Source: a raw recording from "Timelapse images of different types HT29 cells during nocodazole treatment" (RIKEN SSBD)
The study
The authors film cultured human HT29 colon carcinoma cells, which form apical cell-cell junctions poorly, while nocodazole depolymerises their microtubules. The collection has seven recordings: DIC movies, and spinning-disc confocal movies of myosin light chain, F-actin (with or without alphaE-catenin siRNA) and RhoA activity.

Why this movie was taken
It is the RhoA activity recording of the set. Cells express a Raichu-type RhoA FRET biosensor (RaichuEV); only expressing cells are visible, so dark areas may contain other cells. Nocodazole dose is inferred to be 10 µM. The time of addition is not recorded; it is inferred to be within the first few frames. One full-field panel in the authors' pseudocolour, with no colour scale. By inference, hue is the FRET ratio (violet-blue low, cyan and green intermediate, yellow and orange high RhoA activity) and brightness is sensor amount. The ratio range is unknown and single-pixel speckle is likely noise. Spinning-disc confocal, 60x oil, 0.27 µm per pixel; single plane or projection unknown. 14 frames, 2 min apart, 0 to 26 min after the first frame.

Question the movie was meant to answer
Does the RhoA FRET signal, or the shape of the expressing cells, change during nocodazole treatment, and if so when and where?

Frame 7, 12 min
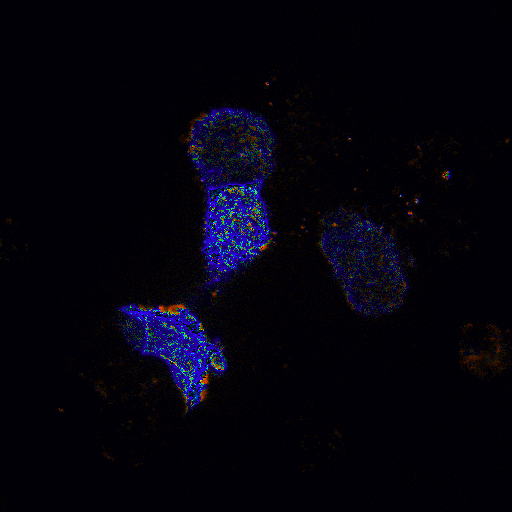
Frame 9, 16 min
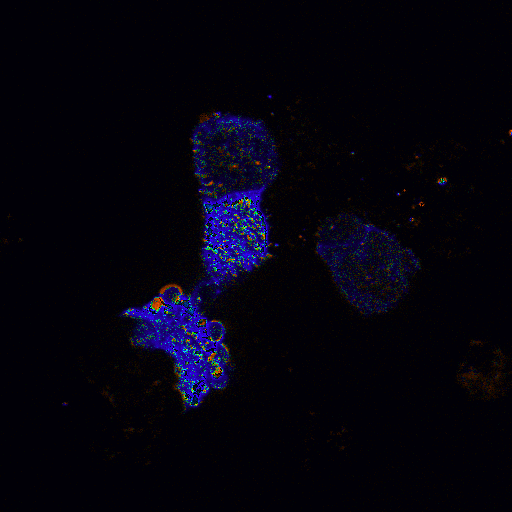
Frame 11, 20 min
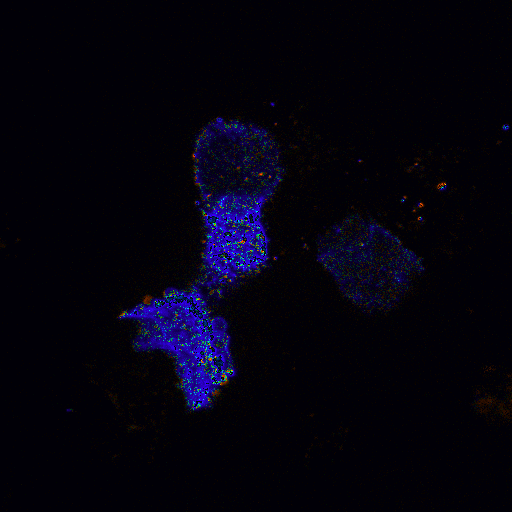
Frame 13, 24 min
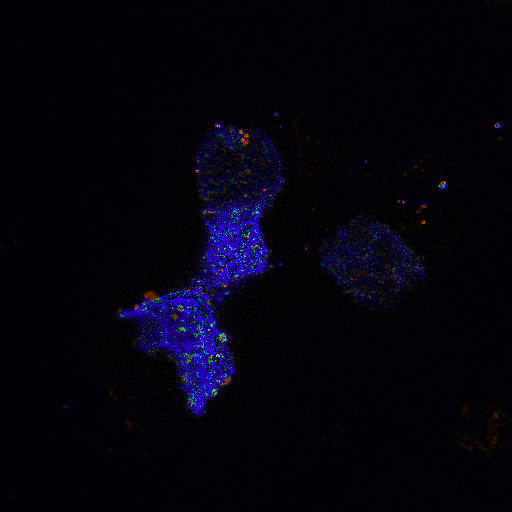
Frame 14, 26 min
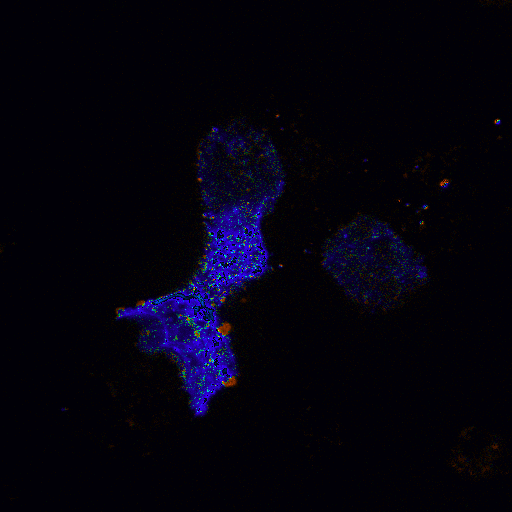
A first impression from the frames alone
Whole blebs read high RhoA too often for weak signal alone, and perhaps too often for simple motion error. Frames: several blebs read high across most of their area at 14, 18, 22 and 26 min. At 16 min the high reading is mainly an outer crescent, and at 20 min most blebs read low. Dimness alone is a poor explanation, because the thin lobe of the same cell, the faint link at 10 to 14 min and the two dim cells are also weak but read mostly low. Established knowledge: bleb expansion is usually faster but briefer than retraction, so a two-minute sampler should meet retracting blebs more often. Inference: channel-delay error should produce high outer crescents during expansion and low rims during retraction. It should rarely make a whole bleb high unless the delay between channels is long. A real, stage-specific RhoA-GTP pulse, perhaps as cortex is rebuilt, therefore deserves a test. The drifting fragments that also read high and the unknown exposure gap keep confidence low.

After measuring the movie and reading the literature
Orange blebs: movement more likely than RhoA pulse
Bubbles on one drug-treated cancer cell turn the top "high RhoA" colour, but 81 of 96 drifting-speck detections also split into two colours, so movement between exposures is the likelier cause, although only 2 of 13 orange patches themselves show a sign of this.

The test that would settle this, comparing bleb outlines in raw donor and FRET images, cannot be run. The substitute mostly failed to show motion on the orange blebs themselves: a second, blue outline surrounds 1 of 13 orange patches, and one more is a crescent. What follows is therefore a judgement about the likelier cause.

Nocodazole makes HT29 cells bleb, which the source paper links to Rho. In the single RhoA movie, blebs on one angular cell turn wholly orange, which the inferred scale reads as very high RhoA activity. That is seen: patches at 14, 18, 22, 24 and 26 min are 98-100% top hue. Crescents dominate at 16 min, and one small patch remains at 20 min.

The first reader was right that dimness alone fails. The equally dim lobe is 71% bottom hue and 4.6% top hue, and the dim cells have no coherent orange patch inside.

The best evidence for motion comes from outside the cells. Of 96 drifting-speck detections, 81 split into blue and orange halves farther apart than shuffled colours allow, with about 5 expected. The halves point in many directions, so a fixed offset is not enough. Specks should have no RhoA cycle. Detections repeat over frames, and extending this to blebs is inference. Whole blebs appear between frames, and a synthetic ratio of successive frames makes whole-bleb regions, but over two minutes, longer than any likely channel delay. Edge windows go orange without more intermediate hues; a missing denominator predicts this, and so would a large, clipped RhoA rise.

Several results went against motion. Eleven of 13 patches carry no sign of it. The nested contours seen by eye are not clear double rims in radial profiles. The one-sided orange edge at 8 min is in 1 of 4 cells, so it was not a shared shift. Bleb stage could not be assigned.

The reader's asymmetry argument is still weakened, because the cell already sits at the lowest hue and errors that lower the ratio are hard to see.

Processing could have produced the effect: ratio division, clipping at both palette ends and sequential exposure would each contribute. Whether the image is a projection is unknown; projecting stacks taken one channel at a time would lengthen the delay. The paper names one camera and, in the passages read, no delay.

The nearest opened work, in DLD1 cells, already places RhoA on retracting blebs. I put motion at about 70%, with a real rise, alone or mixed in, at about 25%.

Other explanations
Real stage-specific RhoA-GTP rise as main cause, about 12%. For: RhoA is known on retracting bleb membrane, bulk RhoA activation is reported, and 11 of 13 patches are orange without a second outline. Against: specks with no expected RhoA cycle show the same extreme colours; no intermediate hues accumulate. Untested: bleb stage.

Mixture of a real rise and motion error, about 13%: clipping would hide it.

Weak signal or background-subtraction error alone, about 3%: known at dim edges, but intensity-matched lobe and dim-cell pixels stay speckled and mostly non-orange. The first reader was right here.

Fixed channel offset alone, about 2%: speck directions scatter. The steady small left excess in the middle cell (0.01-0.27 outside frame 5) and speck bias suggest a minor offset.

Saturation wrap-around (inferred from black rings with next-hue cores) affects bright cell regions, not moderate-brightness orange blebs.

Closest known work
Nearest opened paper: PMC7817837 (passages): DLD1 colorectal cells; bleb expansion much faster than retraction, and RhoA on retracting, Rnd3 on expanding membrane, citing the group's earlier work. Left as new if the pulse were real: a Raichu ratio rise filling nocodazole-induced HT29 blebs, which is not shown here.

PMC5705652 (passages; source): same cells, drug and probe; no bleb-level ratio claim in the passages read.
PMC13364714 (passages): Rhotekin-RBD sensor puts RhoA activity at leader-bleb tips in confined melanoma cells; different bleb type.
PMC8418531 (passages): ratio artefacts at dim cell edges from noise and background; related, not between-channel motion.
PMC2603592 (abstract only): cell movement challenges FRET analysis; proposes image registration.
PMC4632591 (abstract only): bleb retraction model.

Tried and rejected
Dimness alone: rejected.
Fixed offset alone: rejected by scattered speck directions.
Whole-field shift at 8 min: my earlier reading, withdrawn; 1 of 4 cells shows the asymmetry.
Second outline around orange blebs: found in 1 of 13. My earlier statement of a second blue contour inside the 16 min upper bleb is withdrawn; the profile has one rim.
Bleb stage from neighbouring frames: inconclusive; background share of orange area was 0.08-1.0 in the previous frame and 0-0.78 in the next.
Ratio gap from speckle: heavy-tailed, not used.
DIC whole-field activity and patch correlation gave no bleb lifetime.
First speck count included faint background; repeated with a brightness cut and a shuffle null.

